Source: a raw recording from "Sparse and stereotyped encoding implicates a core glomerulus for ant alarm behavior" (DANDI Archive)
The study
The authors image odour-evoked calcium responses in the antennal lobe, the brain's first smell centre, of living clonal raider ants (Ooceraea biroi). They ask how alarm pheromones are represented across glomeruli and how alike this is between individuals. Ants received alarm pheromones, general odorants or paraffin oil (negative control).

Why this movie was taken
It is one trial of the unilateral alarm pheromone series, not chosen for what it shows. A worker 97-104 days into adulthood (ObirOrco-QF2, 15xQUAS-GCaMP6s, ie1-DsRed) received 3% 4-methyl-3-heptanol from 2.3 to 7.3 s. GCaMP6s in olfactory sensory neuron axons brightens as calcium rises. Right antennal lobe; up is lateral, right anterior, though the picture may be rotated or mirrored. 40 volumes, about 1.2 s apart, 0 to 47.18 s; 0.385 µm per pixel. Maximum projection of 8 of 33 planes, 15 µm apart, 35-140 µm deep, so depths are merged and some skipped. Left: fluorescence, dim planes brightened. Right: largest dF/F among planes against the first two volumes, black 0% or less to white +150%; falls are not shown. Sideways shifts were corrected per plane; depth drift and bleaching were not. Movement can cause speckle, patches or bright edges on the right.

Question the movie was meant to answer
Does fluorescence in the antennal lobe change around this odour stimulus and, if so, where, when and for how long?

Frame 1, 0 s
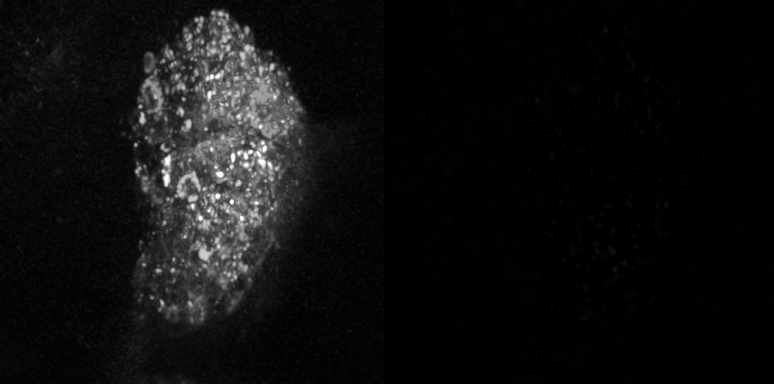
The olfactory sensory neurons of this living ant are at rest, with odour due at 2.3 s. Their cell bodies lie in the antenna, outside the field, and only their axons are seen here, ending in the antennal lobe. From other work, neurons expressing the same odorant receptor generally converge on one glomerulus, and clonal raider ants have about 500 glomeruli. When an odorant opens receptor–Orco channels, spikes travel to the axon endings, calcium enters through voltage-gated channels and transmitter is released onto projection neurons and local interneurons. GCaMP6s, driven through Orco, reports that calcium on the sensory side only.

The lobe is packed with bright grains, probably axon varicosities and terminal clumps, among dimmer neuropil. A few ring-shaped profiles with dark centres are probably glomeruli whose axons end mainly in an outer shell. This uneven resting glow reflects reporter level, axon density and resting calcium together, so a bright site is not necessarily an active one. The dF/F map is nearly empty, as expected because this volume is part of its own baseline; the faint flecks are noise.

The trial tests whether 4-methyl-3-heptanol, an alarm pheromone, recruits a few discrete glomeruli or many, and how long their calcium stays raised.

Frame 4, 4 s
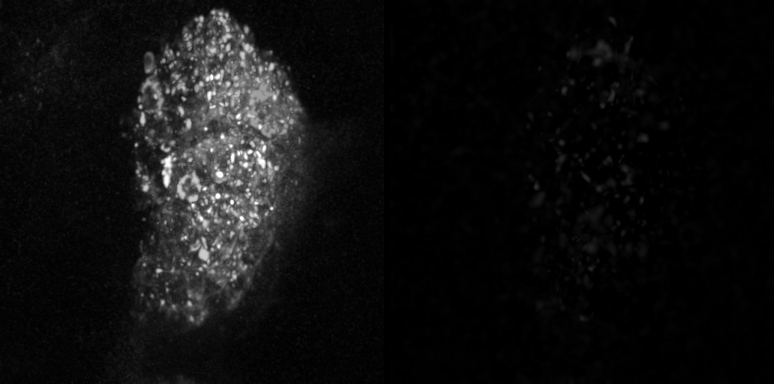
About a second into the odour, the sensory axons show at most a weak, uncertain calcium rise, and no glomerulus has lit up strongly. By 4 s the dF/F map has faint, broad patches near the presumed lateral end of the lobe and another around its middle. The lateral patch was barely there at 2 s and is now clearer, so it could be early calcium entry into axon endings sharing a receptor. The fine grains scattered over the whole lobe are less convincing: they appeared at 2 s, right at odour onset, and would also arise if bright varicosities shifted slightly against the baseline volumes.

The resting pattern of grains and ring-shaped profiles is nearly unchanged, so any rise is small beside resting fluorescence. Odour delivery, receptor activation and GCaMP6s binding all take time, so a response may still be building. A true one should grow and stay within the same glomerulus-sized territory.

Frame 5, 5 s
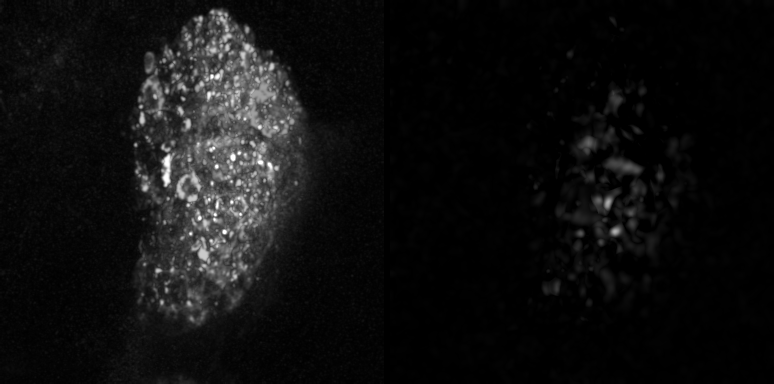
The middle of the lobe now shows scattered dF/F increases while odour is still arriving, but tissue movement probably accounts for much of this. Several broad patches and two or three brighter spots have appeared since 4 s. In the same region the resting anatomy changed too: some bright varicosities vanished, others appeared and a small ring-shaped profile came into view, whereas the large rings and grains along the lobe's edge stayed put. Calcium would brighten axon endings in place rather than swap one set for another. The brain probably shifted in depth while some planes were being scanned, perhaps from muscle or gut movement, which odour itself might provoke.

The larger smooth patches could still include calcium entry into glomerular axon endings, hidden among the displaced grains. The lateral patch has faded although odour continues, so my earlier suggestion that it was early calcium entry is weakened. A genuine response should outlast the movement.

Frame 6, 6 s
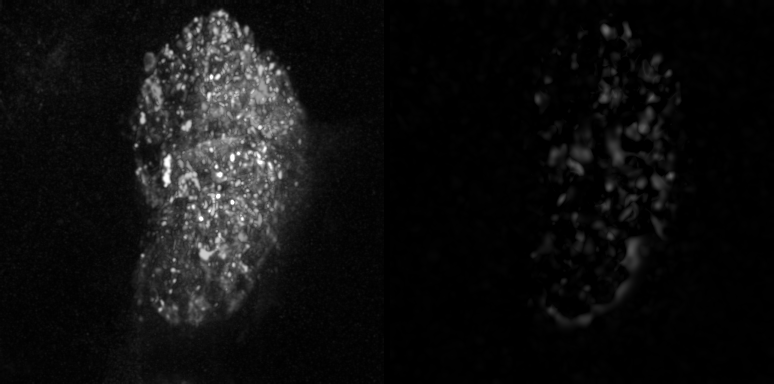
The antennal lobe is now moving as a whole, and this hides whatever calcium response the sensory axons may be making while odour is still on. The large ring-shaped glomerulus at the lobe's edge has lost its clear outline, and the one nearer the middle has opened into a broken arc, as if each were being cut at a different depth. This extends the shift I described at 5 s, when those edge rings still held steady. A smooth dF/F crescent also follows the outer border around the presumed medial end, where the lobe has probably moved into space that was dark during baseline.

The two brightest spots from 5 s have faded, and smaller patches are scattered over nearly the whole lobe. Axons sharing a receptor should instead brighten together in one stable territory. One broad patch near the middle lies close to its 5 s position and could contain real calcium entry, but its identity is uncertain. No odour response can be assigned yet, nor can a modest one be excluded.

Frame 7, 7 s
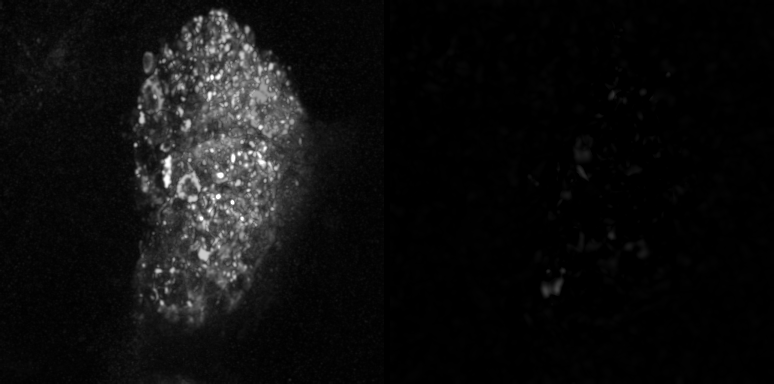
The antennal lobe has settled back close to its resting position just before the odour valve closes, which shows that most of the brightening at 6 s was movement. The ring-shaped glomeruli at the edge and near the middle have regained their outlines, while the scattered patches and the outer crescent have nearly gone. GCaMP6s calcium signals decay gradually and would not normally vanish together as the anatomy realigns.

A few weak dF/F patches remain. The rounded one near the middle keeps its place but has fallen to under a third of its 5 s strength as the lobe realigned, so displacement explains most of it, and the thin sliver beside it looks like residual misalignment. Near the presumed medial end, a paired patch that was already present at 5 s and weaker at 6 s is the strongest now; tissue slightly off in depth is the likelier cause. No glomerulus yet shows a clear calcium rise, so any response of the sensory axons to this odour is either very weak or still to come.

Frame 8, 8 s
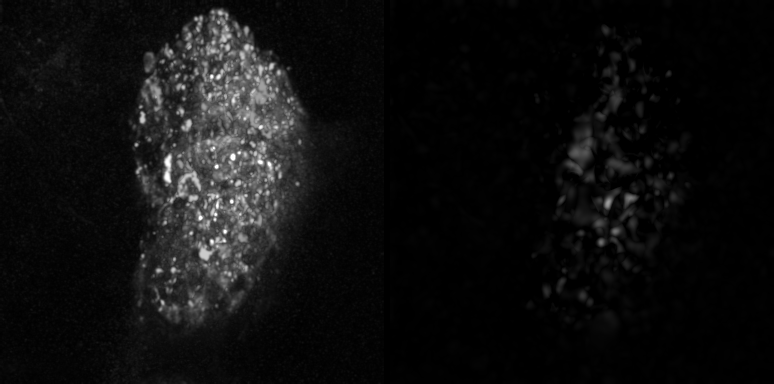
The antennal lobe has moved again just after the odour valve closed, so most of the new brightening cannot be read as sensory calcium. The ring-shaped glomerulus near the middle has opened into the same kind of broken arc as at 6 s, the edge ring is blurred, and many varicosities have changed. The strongest dF/F sites are small wedges, spots and curved slivers, which fits displaced tissue better than axons of one receptor type brightening together. The rounded middle patch is larger and brighter, but it has brightened each time the lobe shifted and is probably displaced tissue too. Recurring muscle or gut movement is likely; with only two volumes before odour, the trial cannot show whether odour provoked it.

One change is different. A faint, smooth, glomerulus-sized patch about 11 µm across has appeared in dim tissue just beyond the medial tip of the lobe. It was absent in both the displaced volume at 6 s and the settled one at 7 s, so a return to an earlier position does not explain it. It may be the first calcium entry into the axon endings of one glomerulus, starting about 5 to 6 s after the valve opened. Signal is also rising near the anterior edge, where displaced grains still confuse it. A true response should stay when the lobe settles.

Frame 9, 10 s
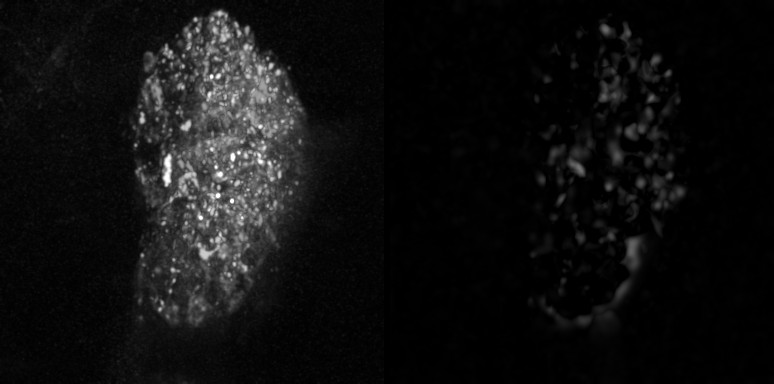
The antennal lobe remains displaced about 2.5 s after the odour valve closed, but two local signals now stand out as probable calcium rises in sensory axons. The lobe has returned to almost the same displaced position as at 6 s: the smooth dF/F crescent along the medial border and many of the scattered patches are the same, which is what tissue returning to one offset should give. Against that matched background, the rounded patch at the medial tip is new and stronger than at 8 s, and a spot has appeared at the presumed anterior edge, over a compact grain that was not visible at 6 s. Displacement alone should have reproduced the 6 s pattern without adding these.

The delay of several seconds after valve opening need not mean slow neurons, since odour takes time to travel to the antenna; in this laboratory's related work the switch to the odour vial had a 3 s delay (PMC11265976).

The rounded middle patch has dimmed and broken up, leaving mainly the curved sliver beside it. Both have so far varied with the lobe's position, so they are probably movement.

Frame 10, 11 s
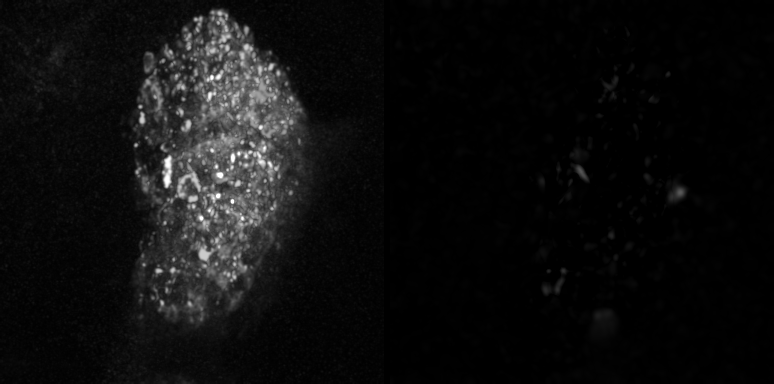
The antennal lobe has returned close to its resting position, and two sensory-axon signals remain while the rest clears. The ring-shaped glomerulus near the middle has closed again, and nearly all the scattered patches and the outer crescent vanished together within one volume, so those were displacement.

About 4 s after the valve closed, the spot at the presumed anterior edge has risen to roughly 50% above baseline, and the smooth rounded patch at the medial tip persists. The lobe now lies almost exactly where it did at 7 s, when neither was present, so a position error is an unlikely cause. Calcium entering the axon endings of two receptor types, hence two glomeruli, fits better. In a second recording of this odour from the same ant, the same two sites begin to rise at about the same time, which makes an odour response the best explanation. Such sparseness agrees with other recordings in this species, where alarm pheromones activate only a few of about 500 glomeruli (PMC11265976).

The sliver beside the middle ring and the small pair near the medial end are still visible. Both sit next to bright structures where a small offset leaves an edge, and they are probably residual movement.

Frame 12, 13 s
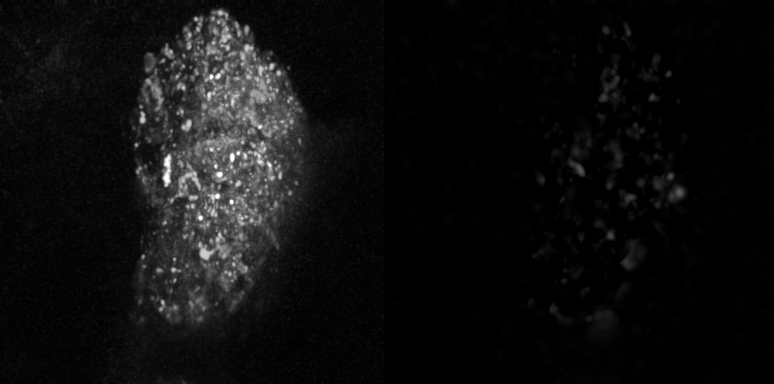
The antennal lobe stayed settled for about another second and then shifted again by 13 s, a third bout of movement more than 5 s after the odour valve closed. Bouts recurring without odour suggest ongoing body or gut movement, although lingering arousal by the alarm pheromone remains possible. The ring-shaped glomerulus near the middle has again opened into an arc, and patches have returned across most of the lobe, including a broad wedge near the anterior-medial border, so these new signals are probably displacement.

The two probable responses do not follow this pattern. The anterior edge spot kept its place and most of its brightness through the settled volumes and into this shift, and the rounded medial-tip patch is about as bright as at 10 s and distinct from the weak border signal beside it. This displaced position resembles that at 6 s, when both sites were dark. Lasting calcium in two groups of sensory axon endings therefore fits better than movement. The sliver also persists, beside the bright ring, whereas the medial pair has gone, as residual misalignment would predict.

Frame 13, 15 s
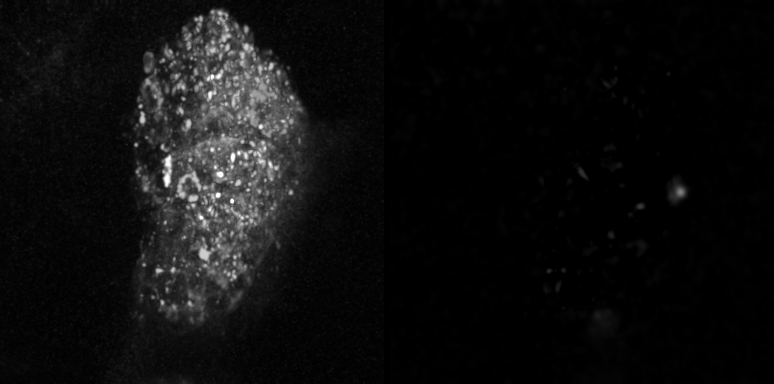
The antennal lobe has settled again about 7 s after the odour valve closed, leaving the two probable odour responses clearly exposed. The ring near the middle has closed and nearly all the patches from 13 s, including the anterior-medial wedge, disappeared within one volume, confirming that they were displacement.

The anterior edge spot is the strongest signal, a bright core 3 to 4 µm across in a dimmer halo of 7 to 8 µm, perhaps a small glomerulus or part of one. It is still rising, to about 75% above baseline, compared with about 50% in the settled lobe at 11 s. The smooth patch at the medial tip, about 11 µm across, has stayed almost constant. That the two sites follow different courses argues against one shared depth drift and fits sensory axons of two receptor types. A rise continuing this long after the valve closed is slow even for GCaMP6s, so delayed odour arrival, lingering odour or prolonged firing of the sensory neurons probably contributes; the movie cannot separate these.

The sliver has narrowed and dimmed with realignment, favouring movement.

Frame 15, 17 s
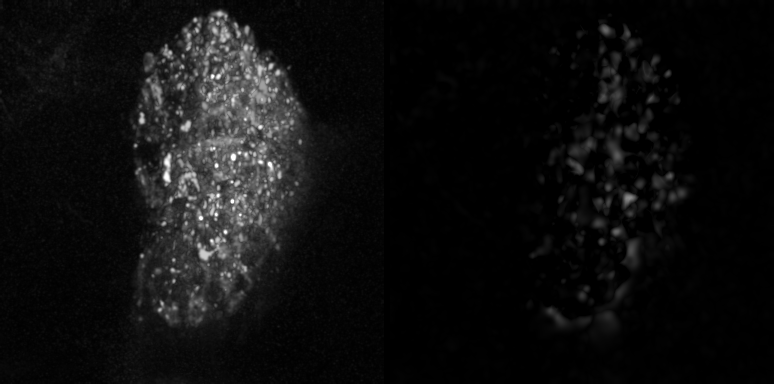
The antennal lobe held still for about one more volume and then shifted again by 17 s, a fourth bout of movement nearly 10 s after the odour valve closed. The ring-shaped glomerulus near the middle has reopened into an arc, patches cover most of the lobe and the crescent along the medial border is back, so this widespread brightening is displacement rather than sensory axons firing together. Such recurrence without odour favours ongoing body or gut movement.

The anterior edge spot had risen slightly further at 16 s, then fell by about half in the same place as the lobe moved. Decaying calcium could contribute, but the abrupt, coincident drop more probably means those axon endings partly left the sampled depths. Even so, it is far brighter than in the similar displaced position at 6 s, before the response. The rounded medial-tip patch lasted through 16 s and remains visible behind the crescent, undimmed, so its broader or deeper territory is less affected by the shift.

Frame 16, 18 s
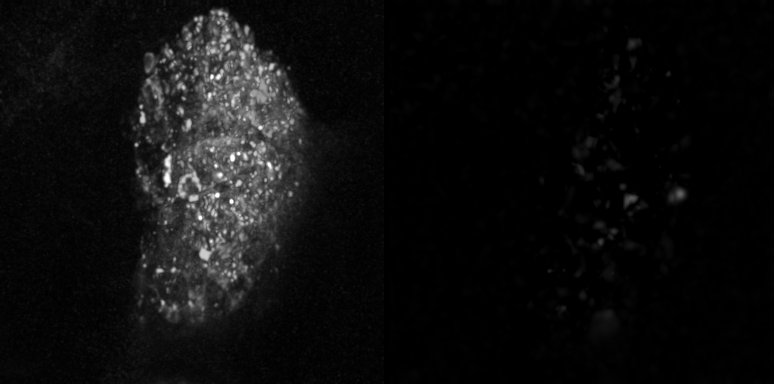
The antennal lobe has returned most of the way to rest about 11 s after the odour valve closed, and the anterior edge spot has reappeared with it. The ring-shaped glomerulus near the middle has closed and the medial crescent has gone, but more small patches remain than at 15 s, so realignment is probably incomplete.

The edge spot's recovery within one volume, as a bright core with a dimmer companion, indicates that its drop at 17 s was mainly those axon endings leaving the sampled depths, not calcium decay. Calcium in this small group of sensory axons therefore still seems raised. The smooth rounded patch at the medial tip is also still present, at about the strength it had in the settled lobe at 15 s. Both probable odour responses have thus outlasted the stimulus by more than 10 s.

An angular wedge in the anterior half stayed in place from 17 s while dimming somewhat; its shape and timing suggest residual displacement.

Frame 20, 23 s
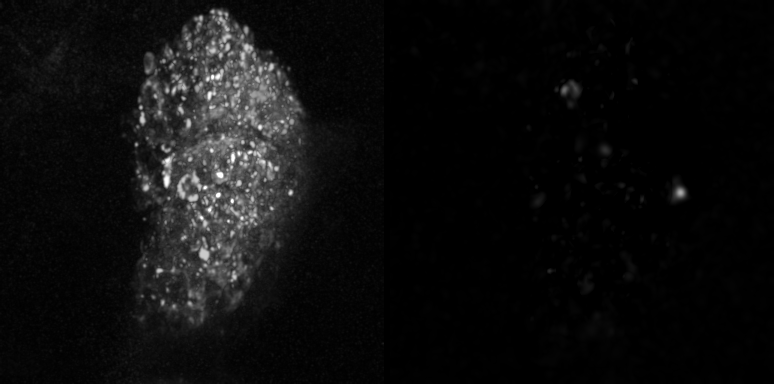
About 16 s after the odour valve closed, calcium in the two responding groups of sensory axons has diverged: the anterior edge spot is at its brightest so far, about 100% above baseline, while the medial-tip patch is fading. The lobe settled at 19 s, shifted at 21 s with patches over most of its area, and settled again by 22 s. The edge spot held through this whole cycle, over a compact varicosity-like grain. The smooth medial-tip patch has fallen to about half its 15 s strength, a gradual decline across several volumes, as expected when calcium is cleared. A separate wedge beside it at 21 s was displaced border tissue and vanished when the lobe settled. Two sites changing in opposite directions are hard to explain by a single drift.

At 23 s, rounded patches have appeared in the lateral-posterior part, near the middle and at the posterior edge. The first was faintly present at 22 s, and a weaker signal lay there at 2–4 s, before any response. The middle ring stays closed, but nearby grains changed and the medial half dimmed, so the lobe probably sits at a slightly different depth. These patches are not convincing sensory activity.

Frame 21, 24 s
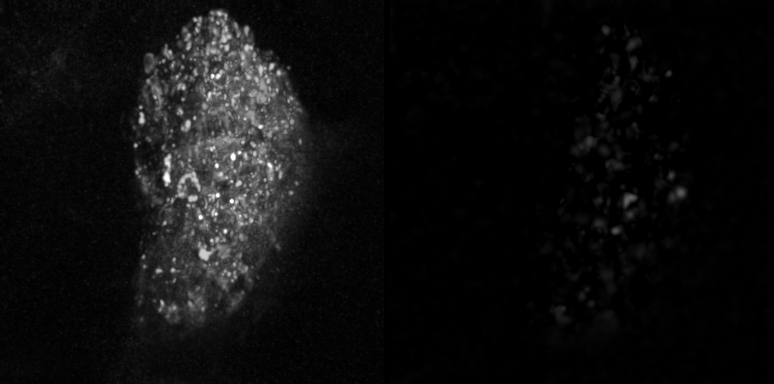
The antennal lobe has swung back into its familiar displaced position about 17 s after the odour valve closed, so the new scattered brightening is again movement rather than sensory axons firing together. The ring-shaped glomerulus near the middle has reopened into an arc, and small patches and slivers cover most of the lobe, densest in its anterior half. An angular wedge there resembles the one seen at 17–18 s, as expected if the same tissue returns to the same offset. The shifts from 10 s onward have recurred about every 3.6 s, which suggests a roughly rhythmic source, possibly gut or muscle pumping.

The rounded lateral-posterior and posterior-edge patches from 23 s vanished within one volume. GCaMP6s would probably have left a fading signal in place, so both were more likely displacement than spontaneous activity.

The anterior edge spot dimmed but kept its place, with a weaker companion beside it. It dimmed with a shift, as at 17 s, so position affects its brightness, but it remains well above its level in displaced volumes before the response, which supports calcium still being raised there.

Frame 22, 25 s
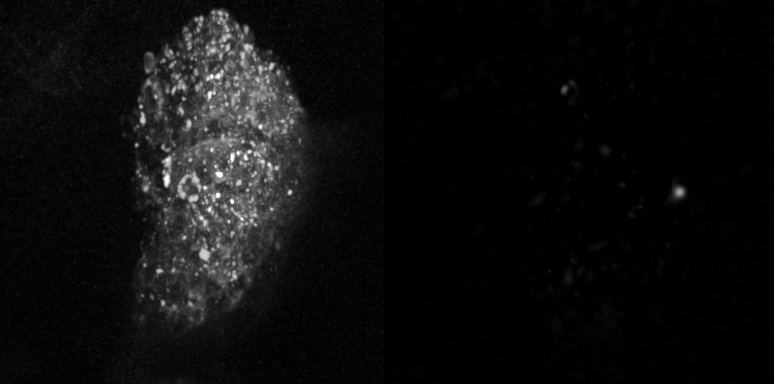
The antennal lobe has settled again about 18 s after the odour valve closed, leaving the sensory axon endings at the anterior edge as by far the strongest signal. The ring-shaped glomerulus near the middle has closed, and the anterior wedge and nearly all the scattered patches vanished within one volume, as expected when displaced tissue realigns. The edge spot has returned to nearly its 23 s brightness over a compact, varicosity-like grain, while its companion has become part of a faint halo. Its dimming at 24 s was therefore probably those endings leaving the sampled depths, and its calcium seems to have reached a plateau. The medial-tip patch has almost faded, so that glomerulus's response has largely ended while the edge endings stay active.

In the lateral-posterior part, a small spot with a thin curved arc beside it has appeared, perhaps where the 23 s patch lay. If it is the same site, its loss at 24 s may have been a depth shift. The arc could equally be residual misalignment around a glomerular shell, and neither signal is clearly odour-driven.

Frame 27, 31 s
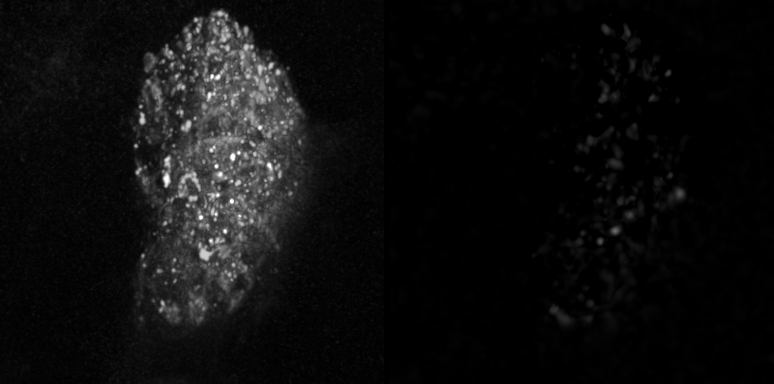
The antennal lobe has gone through two more displacements, a partial one at 28 s and a fuller one now, about 24 s after the odour valve closed. The ring-shaped glomerulus near the middle stayed nearly closed at 28 s but is an open arc at 31 s, with patches across most of the lobe and a weak crescent at the medial border. The spacing still fits a source repeating every 3 to 4 s, probably body or gut movement.

The anterior edge spot dimmed at 28 s, recovered at 29–30 s to a little below its 25 s level, and is weak again with this shift. Its return to the same axon endings fits a prolonged calcium response that is now declining slowly, sampled less well whenever the lobe moves. The medial-tip response is no longer clear.

The small lateral-posterior spot reappeared in place at 29–30 s after being absent at 27–28 s, so it is a repeatable site whose visibility probably depends on depth. A bright wedge between the middle and anterior edge, faint at 27 s and strongest at 28 s, vanished by 29 s, faster than GCaMP6s would probably decay, and had appeared in earlier displaced volumes too.

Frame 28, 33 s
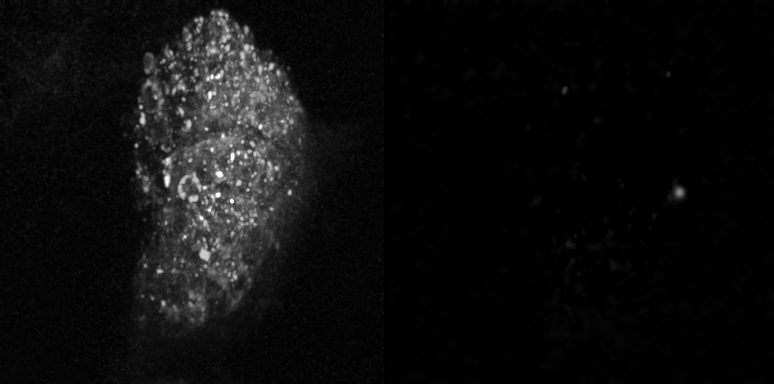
The antennal lobe has settled again about 25 s after the odour valve closed, and the sensory axons across most of it are back near baseline. The ring-shaped glomerulus near the middle has closed from an open arc, and nearly all the scattered patches and the weak medial-border signal vanished within one volume, so the brightening at 31 s was again displacement. The near-empty map argues against a broad, lasting calcium rise, although uncorrected bleaching could hide a weak one.

The anterior edge spot has recovered and is by far the strongest signal, at about 80% above baseline. The compact grain beneath it was hardly visible in the displaced lobe and is distinct now, which supports those endings moving in and out of the sampled depths. It is slightly weaker than in the settled lobe at 25 s, as a slowly decaying calcium response would be. The medial tip, which responded with it, is back at baseline, so the two glomeruli differ in how long their sensory input lasts.

A small lateral-posterior spot, probably the repeatable site from 29–30 s, has also returned with realignment and is not tied to the odour.

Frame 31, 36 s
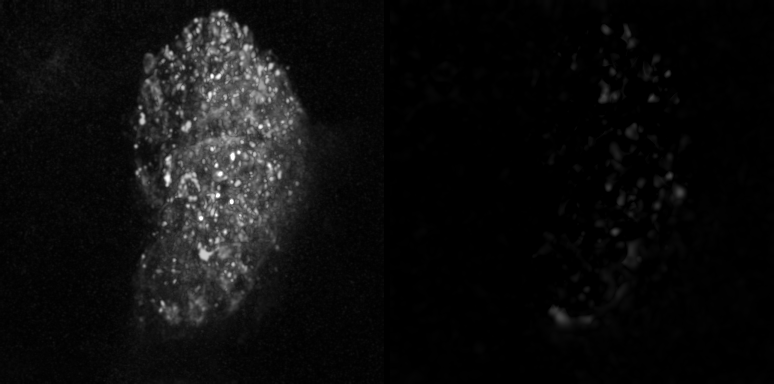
The antennal lobe stayed near rest until 34 s, drifted partly out of register at 35 s and was fully displaced by 36 s, nearly 29 s after the odour valve closed. The ring-shaped glomerulus near the middle kept its shell through 35 s, while small patches spread first through the medial half. It then opened into an arc as patches appeared across most of the lobe and a crescent returned at the medial border. This graded onset fits tissue gradually leaving the sampled depths better than sensory axons firing together. About 5 s separates this full displacement from the one at 31 s, so the rhythm is looser than the earlier 3 to 4 s spacing; body or gut movement remains likely.

The anterior edge spot was unchanged at 34–35 s and is weak now, just as its underlying grain disappeared, so this drop is position rather than the end of the response. The lateral-posterior spot also lasted through 35 s and is now lost; it comes and goes with the lobe's position and shows no sign of being odour-driven.

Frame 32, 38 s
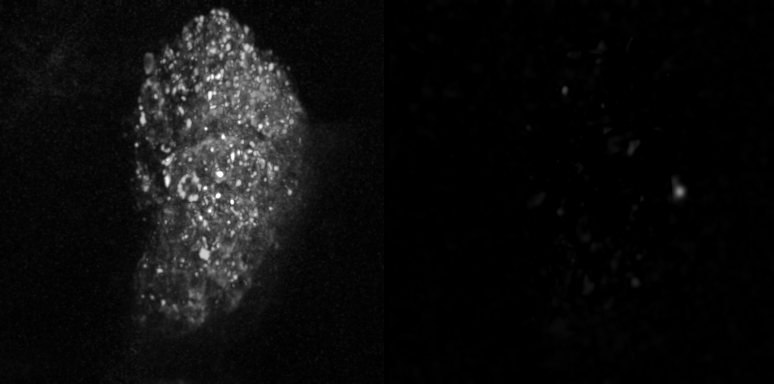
The antennal lobe has returned close to rest within one volume, about 30 s after the odour valve closed, and no broad sensory axon activity remains. The ring-shaped glomerulus near the middle has closed into a nearly complete beaded shell, while the medial-border crescent and most of the scattered patches have vanished together. The drift out of place took about two volumes but the return only one, perhaps a gradual push and quick relaxation of gut or muscle, though one cycle at this sampling rate is weak evidence.

The anterior edge spot recovered at once to the level it had at 35 s, and its underlying grain is distinct again, so these axon endings most likely moved back into the sampled depths. They remain about 80% above baseline at rest, which fits a long-lasting calcium response that is declining only slowly. The small lateral-posterior spot has probably returned too. A wedge between the middle and anterior edge and a faint patch at the posterior edge are probably incomplete realignment.

